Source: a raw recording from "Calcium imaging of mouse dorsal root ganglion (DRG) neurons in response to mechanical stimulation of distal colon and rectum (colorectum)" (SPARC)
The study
Mouse colorectum, spinal nerves and T12 to S1 dorsal root ganglia (DRGs) are kept alive together ex vivo. The colorectum is stimulated mechanically, then chemically, to characterise the sensitivity of colorectal afferents and map their cell bodies across ganglia.

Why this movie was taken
One of many recordings across mice, ganglia and stimuli, not chosen for its content. It shows a T13 DRG from a male, 23 weeks, zymosan group. The file name indicates mucosal shear (fluid flow along the colorectal lining; 20-30 ml/min in the protocol). VGLUT2 sensory neurons express GCaMP6f (brighter when calcium rises); only a small share of a ganglion's neurons serve the colon. Widefield. Top: fluorescence, reduced in size. Bottom: same field, aligned, each spot's rise over its baseline relative to its surroundings (black none, white 5%), lightly smoothed; it hides field-wide changes, and focus shifts, movement or debris can light it up. Rings or crescents during shifts are probably dust. 175 frames, one in 12 of 2100, over about 35 s (timed from this mouse's other recordings); brief events can be missed. Stimulus onset and scale are not recorded.

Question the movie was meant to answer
Do any neurons in this ganglion change calcium during the recording, and if so which, when and for how long?

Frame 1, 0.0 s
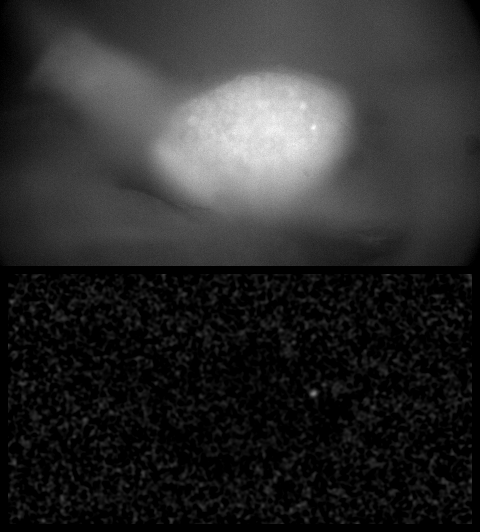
This T13 dorsal root ganglion houses the cell bodies of sensory neurons, each with one axon branch reaching the periphery and another entering the spinal cord; the paler trunk joining one end of the ganglion is nerve or root. In colorectal afferents, shear along the lining would open mechanosensitive channels in the endings, and if spikes invade the soma, voltage-gated calcium channels open and GCaMP6f brightens within a fraction of a second, then fades more slowly as calcium is cleared. The experiment asks which few somata do this during mucosal flow, in a mouse from the zymosan group, a treatment used elsewhere to inflame and sensitise the colon.

At the start the ganglion is largely quiet. Densely packed somata glow with resting GCaMP6f, blurred together by widefield light, and two small cells toward the end away from the trunk stand out. Only the brighter of these is clearly above its own baseline, by roughly 2-3%; its similarly conspicuous neighbour is not. That neuron may be spontaneously active, already driven by the stimulus, or still recovering from earlier firing. A slight focus shift on so bright a spot could mimic this, so the time course must decide. Nothing yet shows that it serves the colon.

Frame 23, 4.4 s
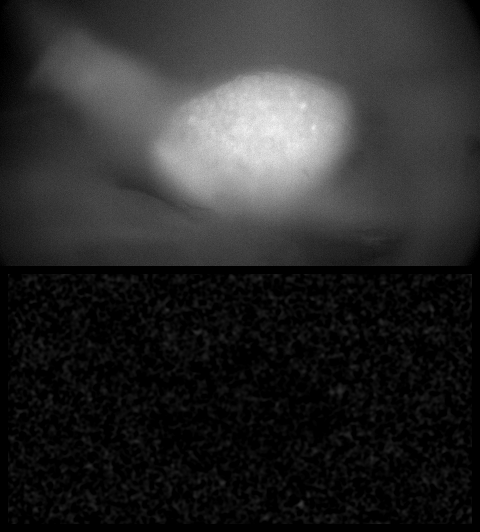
The small neuron that was raised at the start is clearing its calcium. Its excess over its surroundings falls from about 2.5% to 1% by 0.8 s and is lost in the noise by 1.4 s, while the soma itself goes on dimming until about 2.6 s, so the display's zero hides a slower tail. Its conspicuous neighbour stays much the same. This fits a transient whose entry has stopped, with pumps and buffers removing calcium as GCaMP6f releases it. The neuron therefore probably fired just before or as recording began, although its rise was never seen. A much smaller rise, to just under 1%, passes near 3.8-4.0 s.

A separate soma toward the ganglion's middle flickers to about 1% near 1.2-1.4 s and is gone by 1.8 s, perhaps a deep neuron firing one or a few spikes. A broader patch closer to the far margin stays near 1% from about 0.8 to 4.0 s and is weaker at 4.4 s. The tissue lies almost still throughout, which favours a deep, blurred soma over movement, though slow focus drift remains possible. No other neuron shows a sustained rise, so there is no sign yet of a group recruited by shear.

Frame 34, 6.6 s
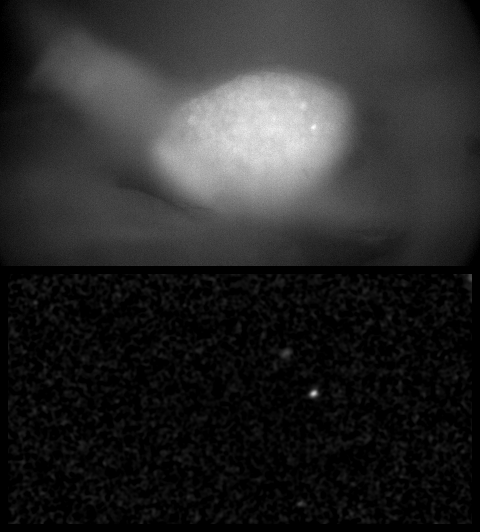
One small neuron toward the end away from the trunk is now loading with calcium, probably because a burst of spikes is invading its soma. It is the same cell that was raised at the start. GCaMP6f is barely above noise at 5.6 s, near 2% at 5.8 s, and climbs to roughly 4% by 6.6 s, when the soma is visibly brighter. In colorectal DRG somata GCaMP6f can resolve single spikes up to about 4 Hz (PMC6513768), so a climb of almost a second, even allowing for the display's smoothing, suggests spikes arriving before calcium is cleared. The equally conspicuous neighbour stays flat, which argues against a focus shift.

The ganglion, motionless until now, starts to jitter at about 4.8-5.0 s. Other shear recordings, including one of this ganglion, begin to shake at about the same time, so this probably marks flow starting, less than a second before the neuron loads. That makes shear a plausible trigger without proving it.

A fainter, broader soma nearer the ganglion's margin rises from about 5.8 s to just over 1%. It may be a deeper neuron recruited by the same input, but two cells rising together could be chance. The earlier far-margin patch has faded into noise.

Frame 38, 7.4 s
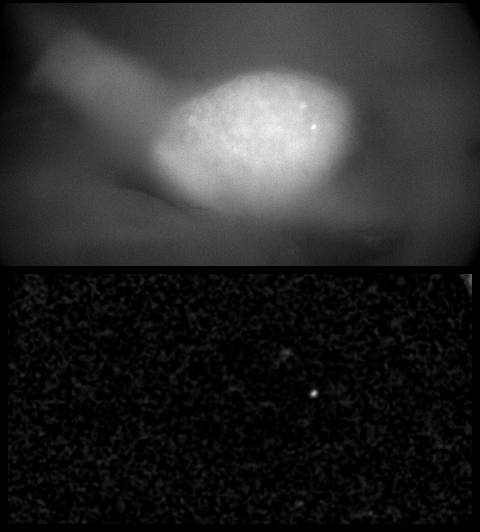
The small neuron keeps most of its calcium load, either because sparse spikes still reach the soma or because clearance is slow. The steep climb has ended: GCaMP6f peaks just above 4% at 6.8 s and slips to about 3.7% by 7.4 s. At the start of the movie the soma's own brightness also fell only gradually after the excess began to fade, so clearance after one burst could look much like this. The present slope therefore does not separate a thinning train from a burst that has ended.

The fainter, broader soma nearer the margin holds just above 1% and is only marginally weaker at 7.4 s, so its calcium too stays raised rather than flashing and vanishing. Its link to the small neuron remains uncertain, although both rose soon after the ganglion began to shake. The whole field dims briefly near 6.8 s and recovers by 7.4 s, without changing which cells stand out. The conspicuous neighbour and the rest of the ganglion stay quiet, so any drive from shear reaches very few cells. A weak spot below the ganglion, present since the opening seconds, lies outside the somata and is probably not neuronal.

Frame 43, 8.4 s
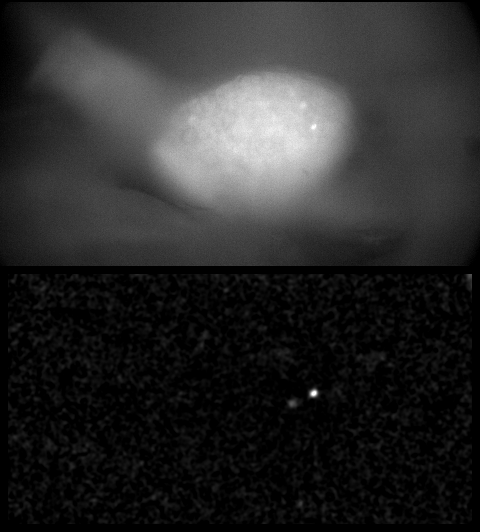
The small neuron is firing again on top of calcium left from its earlier activity. GCaMP6f sags to roughly 3% by 7.8 s, then climbs from 8.0 s to the 5% display ceiling at 8.4 s, so its true peak is hidden. Repeated bursts fit this well, with pumps and buffers clearing only part of the calcium between them.

The deeper neuron toward the ganglion's middle, which flickered faintly near 1.2 s, now joins in more strongly. It is barely detectable at 7.8 s, clear at 8.0 s and near 1.5-2% by 8.2-8.4 s. Its separate position, and its appearance while the small cell was near its low point, argue against scattered light, and its broader, weaker signal suits a soma below the focal plane. The near-coincident rises could reflect shared shear input, since flow is probably on, coupling through satellite glia (gap-junction coupling increases in DRGs after colonic inflammation, PMC4602093) or chance. Its earlier flicker, in still tissue, shows that it can also fire without such a trigger. The margin soma is fading toward noise, and the conspicuous neighbour stays quiet.

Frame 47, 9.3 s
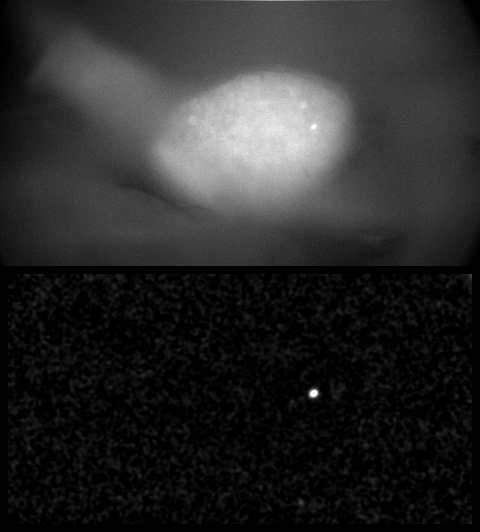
The two active neurons now part ways: the small one keeps loading with calcium, while the neuron toward the middle has stopped firing and is clearing its load. The small soma stays at the 5% ceiling, and its saturated area widens from 8.4 to 9.3 s, so calcium is probably still rising beyond what the display can show. That implies continued spiking rather than slow recovery from the burst near 8 s.

The deeper neuron fades through 8.6 and 8.9 s and is lost in noise by about 9.1 s, a transient of roughly one second that fits one or a few spikes. Its fall while the small cell brightens further rules out scattered light and weakens the idea of continuous coupling between them. Shared shear input remains possible if one ending adapts quickly and the other keeps firing, but so does chance. The conspicuous neighbour stays flat, and no other soma clearly joins.

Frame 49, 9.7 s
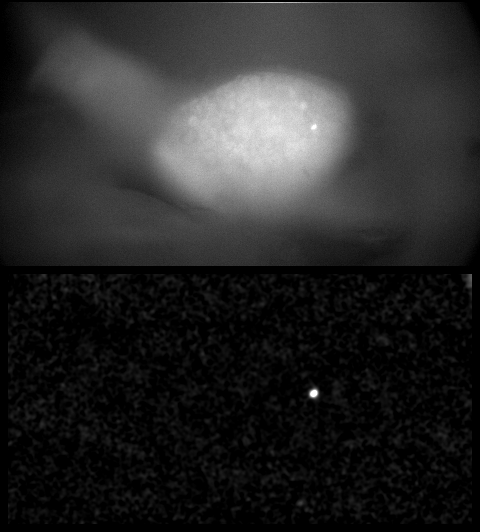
The small neuron is holding a high calcium load rather than still climbing, so entry through its voltage-gated channels and clearance by pumps and buffers are probably close to balance. Its GCaMP6f signal has stayed at the 5% ceiling since 8.4 s, but the saturated area, which widened up to 9.3 s, is now nearly constant through 9.7 s, and the unsaturated light at the soma's edge is level too. Spikes are therefore probably still reaching the soma in numbers that match clearance.

The whole field, tissue and background alike, has been dimming by a few percent since about 8.5 s, and the conspicuous neighbour dims with it while keeping its contrast. This points to a change in stray light or illumination rather than calcium, and the active cell's elevation does not follow it.

The deeper neuron toward the middle stays at baseline, and neither the margin soma nor any other cell rises above noise. Whatever drives the small neuron is now recruiting no detectable partners.

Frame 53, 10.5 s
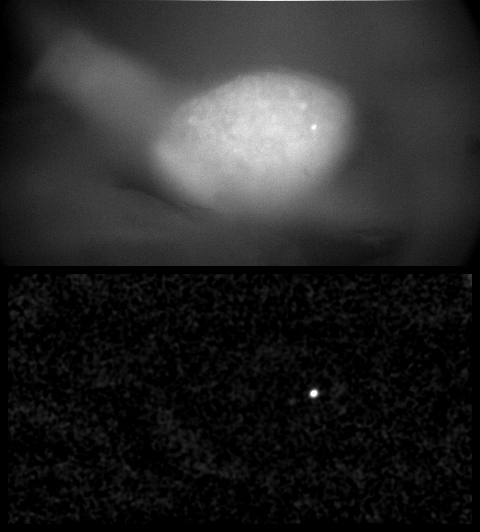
The small neuron has begun to lose part of its high calcium load, as pumps and buffers get ahead of entry. Its GCaMP6f signal still touches the 5% ceiling at 10.5 s, about two seconds after first reaching it, but the saturated area has shrunk by roughly a third since 9.7 s and the unsaturated light around the soma has fallen with it. Firing has probably slowed rather than stopped, since the deeper neuron nearby cleared its much smaller load within about a second, although a large load could also decay slowly.

A very faint band emerges from about 10.1 s along the ganglion's margin near the trunk. It follows the tissue edge rather than any soma and appears while tissue and background are dimming together, so uneven loss of stray light is likelier than a group of neurons being recruited. The deeper neuron is just beginning to rise again at 10.5 s, still below 1%, and the conspicuous neighbour stays flat, leaving one clearly active cell.

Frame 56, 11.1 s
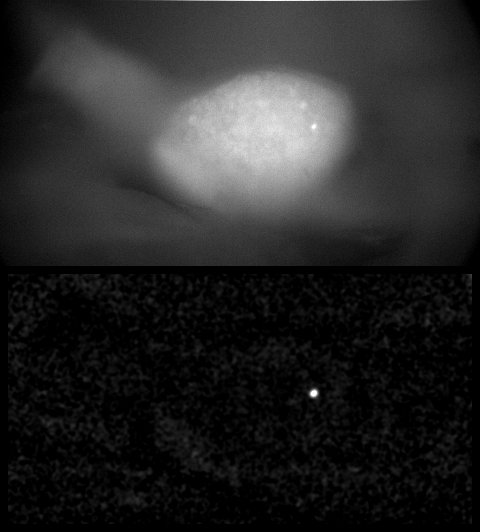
The small neuron is keeping its calcium high at the slightly lower level it reached by 10.5 s, so spikes are probably still reaching the soma and balancing the pumps and buffers. Its GCaMP6f signal stays at the 5% ceiling through 11.1 s with a nearly constant saturated area. The plateau has now lasted about 2.7 s, much longer than the deeper neuron's transient near 8 s, which favours repeated firing over one load decaying out of sight.

The deeper neuron toward the middle fires again, weakly: its signal reaches about 1% at 10.7 s and has nearly faded by 11.1 s. This pulse comes while the small cell is level, so the two are not tightly coupled.

The faint band along the margin near the trunk becomes slightly broader and stronger, but stays well below 1% and resolves into no individual somata. The whole field is still dimming, which explains the band better than recruited neurons. The margin soma stays close to noise.

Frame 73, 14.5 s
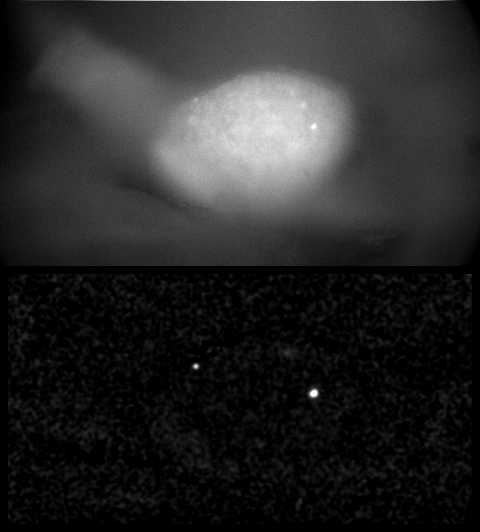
A second small neuron now joins, on the trunk side of the ganglion near its margin, probably because repeated spikes are loading its soma with calcium. Its GCaMP6f signal creeps up from about 11.7 s to 1% by 12.9 s, jumps to 3% by 13.5 s, sags slightly and reaches about 4.5% at 14.5 s, when a spot absent at 11.1 s stands out in the fluorescence. This stepped climb fits successive bursts. The signal brightens in place while nearby somata stay flat, arguing against movement or drifting debris. It starts six to seven seconds after the first cell and the onset of shaking, so a higher threshold to shear or independent activity could explain the delay. In a distension recording from this focal level the same soma also loads in bursts while the first cell stays flat, so its activity is not selective for shear.

The first neuron stays at the ceiling but not at a steady load: its saturated area halves by 11.9 s and regrows by about 14 s, so its firing probably slackened and picked up again. The deeper neuron pulses to about 1% near 12.2 s, and the margin soma returns to 1-1.5% from about 12.3 s. The edge band weakens by 14.5 s without resolving into cells.

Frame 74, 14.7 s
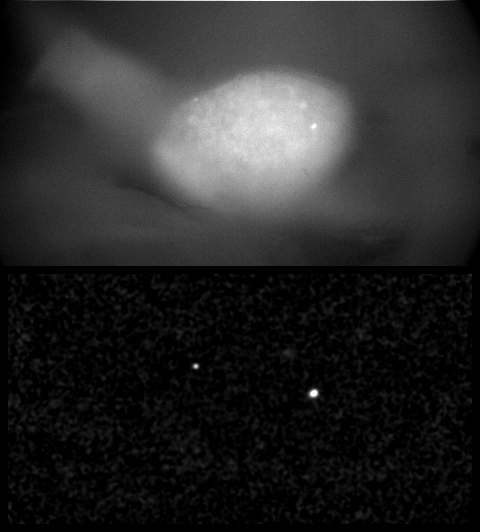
Both active neurons are holding their calcium loads, with no new cell recruited in these 0.2 s. The trunk-side newcomer has stopped climbing for the moment: its GCaMP6f signal is level or very slightly lower than at 14.5 s, a difference no larger than frame-to-frame flicker. The interval is too short to tell whether its spikes have paused or whether entry now balances clearance. The first neuron stays at the 5% ceiling with a nearly unchanged saturated area, so its calcium is probably near steady state for now, although changes above the ceiling are hidden.

The margin soma persists in the same place near 1%, a little weaker than a second ago. Its repeated return to one spot makes random noise unlikely, and it is probably a deep neuron with modestly raised calcium. The conspicuous neighbour and the deeper neuron toward the middle remain quiet.

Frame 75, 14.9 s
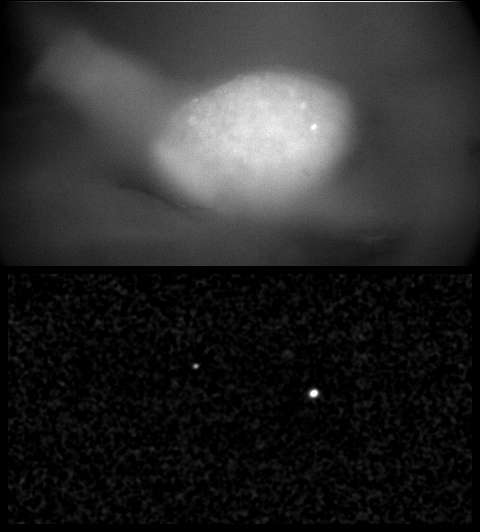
The trunk-side neuron has probably begun clearing calcium, its spikes having paused or slowed so that pumps and buffers now outpace entry. Its GCaMP6f signal drops from near 4% to roughly 3% in 0.2 s, continuing the slight dip at 14.7 s, and the soma stands out less in the fluorescence. The whole field brightens by about 3% over the same interval, recovering from its long dimming, and returning stray light would slightly flatten the contrast of so small a spot. The fall is larger than that would give, so a real loss of calcium is likelier, and a continued fall once the light steadies would confirm it.

The first neuron remains at the 5% ceiling with its saturated area unchanged, so it is probably still firing, though a modest loss above the ceiling would be hidden. The newcomer's decline therefore means that the two cells are not following one common time course.

The margin soma is fading to just below 1%, and no other neuron joins.

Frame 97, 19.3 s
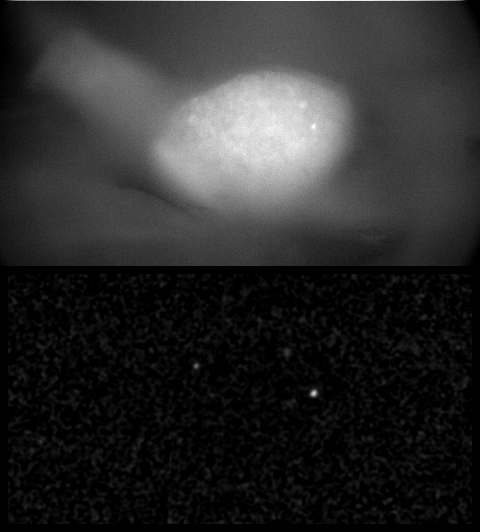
The first small neuron is now clearing its long-held calcium load, probably because its firing has slowed or stopped. Its saturated area shrinks gradually from about 16 s, and GCaMP6f drops below the 5% ceiling at about 18.5-19 s, reaching roughly 4% at 19.3 s as the soma dims. This descent is far slower than the deeper neuron's one-second transient, so spikes may be thinning out rather than ending abruptly. Slow clearance of a large load could look the same.

The trunk-side neuron did stop firing: its signal is nearly gone by 15.7 s and in the noise by 16.3 s, confirming the fall seen at 14.9 s as clearance. It returns from about 18.7 s to about 2% by 19.3 s, probably with a fresh burst, while the first cell is still declining, so the two are not in step.

The margin soma also vanishes and returns, rising from about 18.3 s to 1% by 19.3 s, and the deeper neuron toward the middle begins to lift from about 18.9 s. Three sources stirring together hints at shared drive, and the ganglion is still shaking as if flow continues, but chance remains possible.

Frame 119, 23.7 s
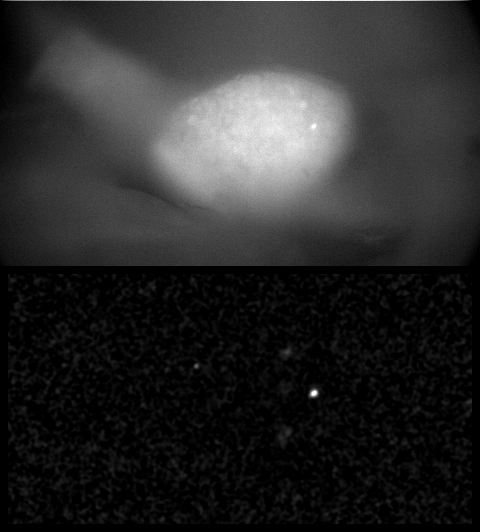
The first small neuron loses most of its calcium load and then reloads it, probably by firing a fresh burst after a brief pause. GCaMP6f holds near 4% to 20.1 s, drops almost into noise by 21.5 s, reappears by about 22.1 s and is back at the 5% ceiling by 22.9 s. The soma still stands out more at this trough than at its dimmest near 2.6 s, so it never fully emptied. The final drop is faster than the decline before it, so continuing spikes probably prolonged that decline, rather than slow clearance alone.

The trunk-side neuron strengthens to about 4.5% at 21.7 s, just when the first cell is at its lowest, falls to about 1.5% by 22.5 s, rebounds to 3% at 22.9 s and is near 2% at 23.7 s. Such humps about a second apart suggest repeated spikes or short bursts. The cells' opposite phases near 21.7 s argue against a focus shift and tight coupling.

Weaker, probably deep somata are active too. The one toward the middle pulses to just over 1% near 19.7 s and is gone by about 21 s, the margin soma stays at 1-1.5% throughout, and a broad patch toward the opposite margin appears from about 21.7 s, peaks near 1.5% at 22.3-22.7 s and weakens by 23.7 s. Shared shear could drive all of them, but their timings differ.

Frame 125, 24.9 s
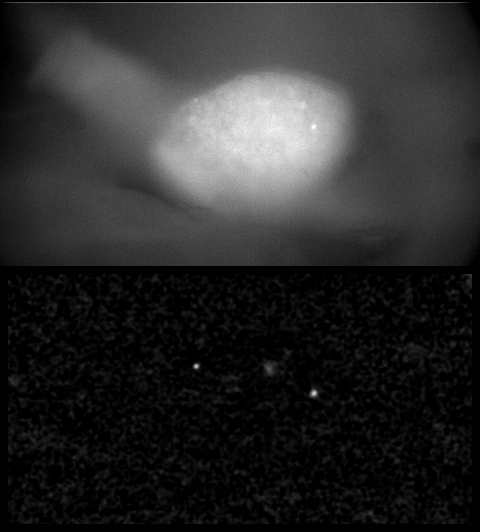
The two small neurons trade places again: the first begins clearing calcium while the trunk-side cell reloads, probably as spiking slows in one and resumes in the other. The first cell's GCaMP6f signal stays at the 5% ceiling until about 24.5 s, then falls to roughly 4% by 24.9 s. The trunk-side neuron climbs from about 2% to near 4%, with a pause near 2.5% around 24 s, and its soma stands out again in the fluorescence. A common focus change would not easily produce opposite trends, so these look like separate bursting patterns. Shared shear drive is neither shown nor excluded.

A broader source between the margin patch and the ganglion's middle emerges from about 24.5 s and reaches 1-1.5% by 24.9 s. It is probably a deep, blurred soma starting to fire. It lies well apart from the deeper neuron active near 8 s and was silent until now, so it is a separate cell. The adjacent margin soma weakens as this source brightens, and the patch toward the opposite margin is lost in noise by about 24.1 s. The conspicuous neighbour stays flat.

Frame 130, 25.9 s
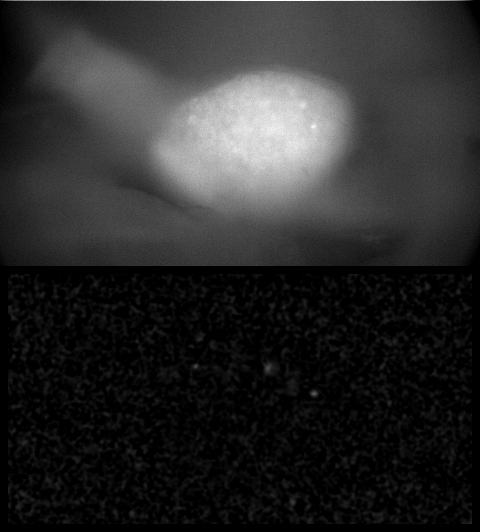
Both small neurons are now clearing calcium together, probably because their spikes have stopped or become sparse. GCaMP6f in the first cell falls steadily from about 4% to under 2%. The trunk-side neuron holds near 4% until 25.1 s, then drops to roughly 1% by 25.9 s, and its soma fades from view. The overlap breaks their recent alternation, so the opposite phases were probably coincidental overlaps of two independent bursting patterns. Defocus is an unlikely cause, because the conspicuous neighbour keeps its brightness and the ganglion's surface stays sharp.

The broad source between them behaves differently. It climbs to about 2% by 25.3–25.5 s, tightens into a rounder spot and only begins to weaken by 25.9 s. Staying in place while both neighbours decline, it is now more likely a deep soma briefly firing than local movement. A very faint patch between this source and the first cell from about 25.7 s is too weak to call a neuron. Shared shear drive remains unproven.

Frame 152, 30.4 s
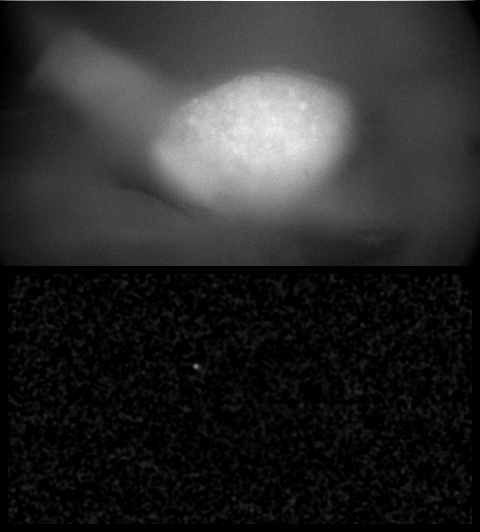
The first small neuron has fallen silent, while the trunk-side neuron keeps firing in repeated short bursts. In the first cell, GCaMP6f drops into the noise by about 26.4-27.0 s and the soma goes on dimming until about 28.5 s, so the last of its load clears slowly. It has probably stopped spiking, its longest quiet spell since the main activity began near 6 s.

The ganglion's shaking stops at about 26.5 s, as it does near 27-28 s in other shear recordings, which probably marks the end of flow. The first cell's decline began some two seconds earlier, so it may have adapted before flow ended.

The trunk-side neuron does not stop. It shows humps of about 2.5% near 26.5 and 28.0 s and 3.5% at 29.4 s, each followed by a dip, and is recovering from the last dip at 30.4 s. Its firing in still tissue rules out movement as the cause and shows that flow is not needed to sustain it, though an after-discharge remains possible.

The broad, probably deep soma dips to about 1% at 26.4 s, pulses again near 26.8 s and fades by about 28.4 s, leaving only a faint flicker near 29.6 s. Its activity lasted about four seconds.

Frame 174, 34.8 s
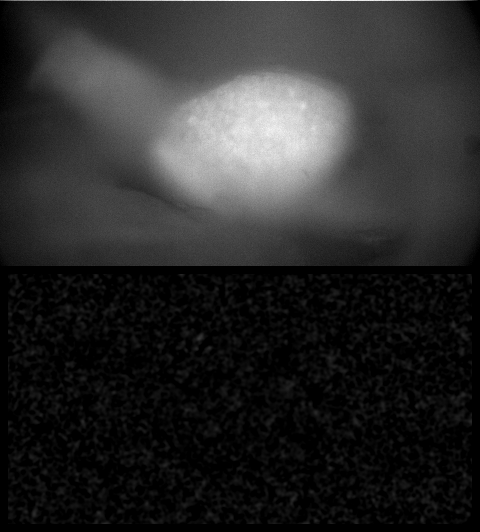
The trunk-side neuron now falls silent too, so the ganglion ends this stretch with no clearly active soma. Its GCaMP6f signal climbs to about 3.5% at 31.2 s, drops to roughly 2% by 31.8 s and is in noise from about 32.6 s onward. That fall takes little more than a second, which fits pumps and buffers clearing the load once spikes stop. The tissue is still and the bright somata at the other end stay visible, arguing against movement or defocus. The first cell shows no sign of reloading, about eight seconds after reaching the noise.

Faint patches in mid-ganglion stay below 1%, and one near the trunk at 34.8 s lies just outside the somata, so none counts as a neuron firing.

Two neurons therefore changed calcium convincingly, the first mostly from 6 to 26 s and the trunk-side one in bursts from about 12 to 32 s, with weaker, probably deep somata joining for shorter spells. If the shaking between about 5 and 26.5 s marks flow, the first cell was active mainly while flow lasted, whereas the trunk-side cell started late and outlasted it by about five seconds. The stimulus itself is not recorded, so neither colonic origin nor shear drive is established.

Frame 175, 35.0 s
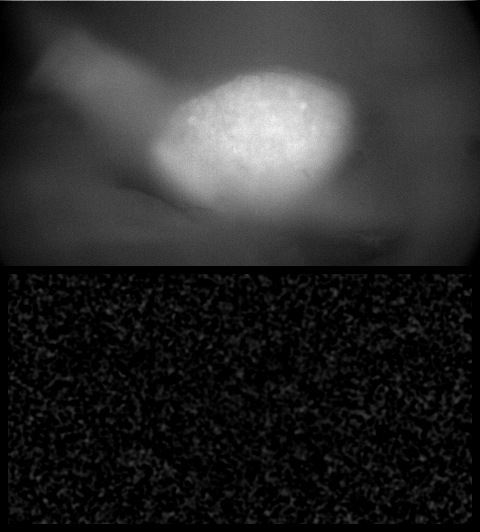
The ganglion stays quiet in the last 0.2 s, with both main neurons at baseline and GCaMP6f reporting no new calcium entry in any soma. The faint spot near the trunk and the mid-ganglion patches seen at 34.8 s have sunk into the noise, which supports not counting them as firing. Background flicker is stronger across the whole field, including outside the ganglion, as it was in the very first frame, so this is not neuronal recruitment.

The trunk-side neuron has now been silent for about 2.4 s and the first for about 8 s. Both had paused and fired again earlier, so the trunk-side cell's short silence could be just another gap between bursts; the first cell's longer one more likely marks a real drop in drive or excitability. For the first cell, an end to flow near 26.5 s, suggested by the tissue coming to rest, is a reasonable cause. It explains the trunk-side cell poorly, because that neuron went on firing in still tissue for about five seconds.

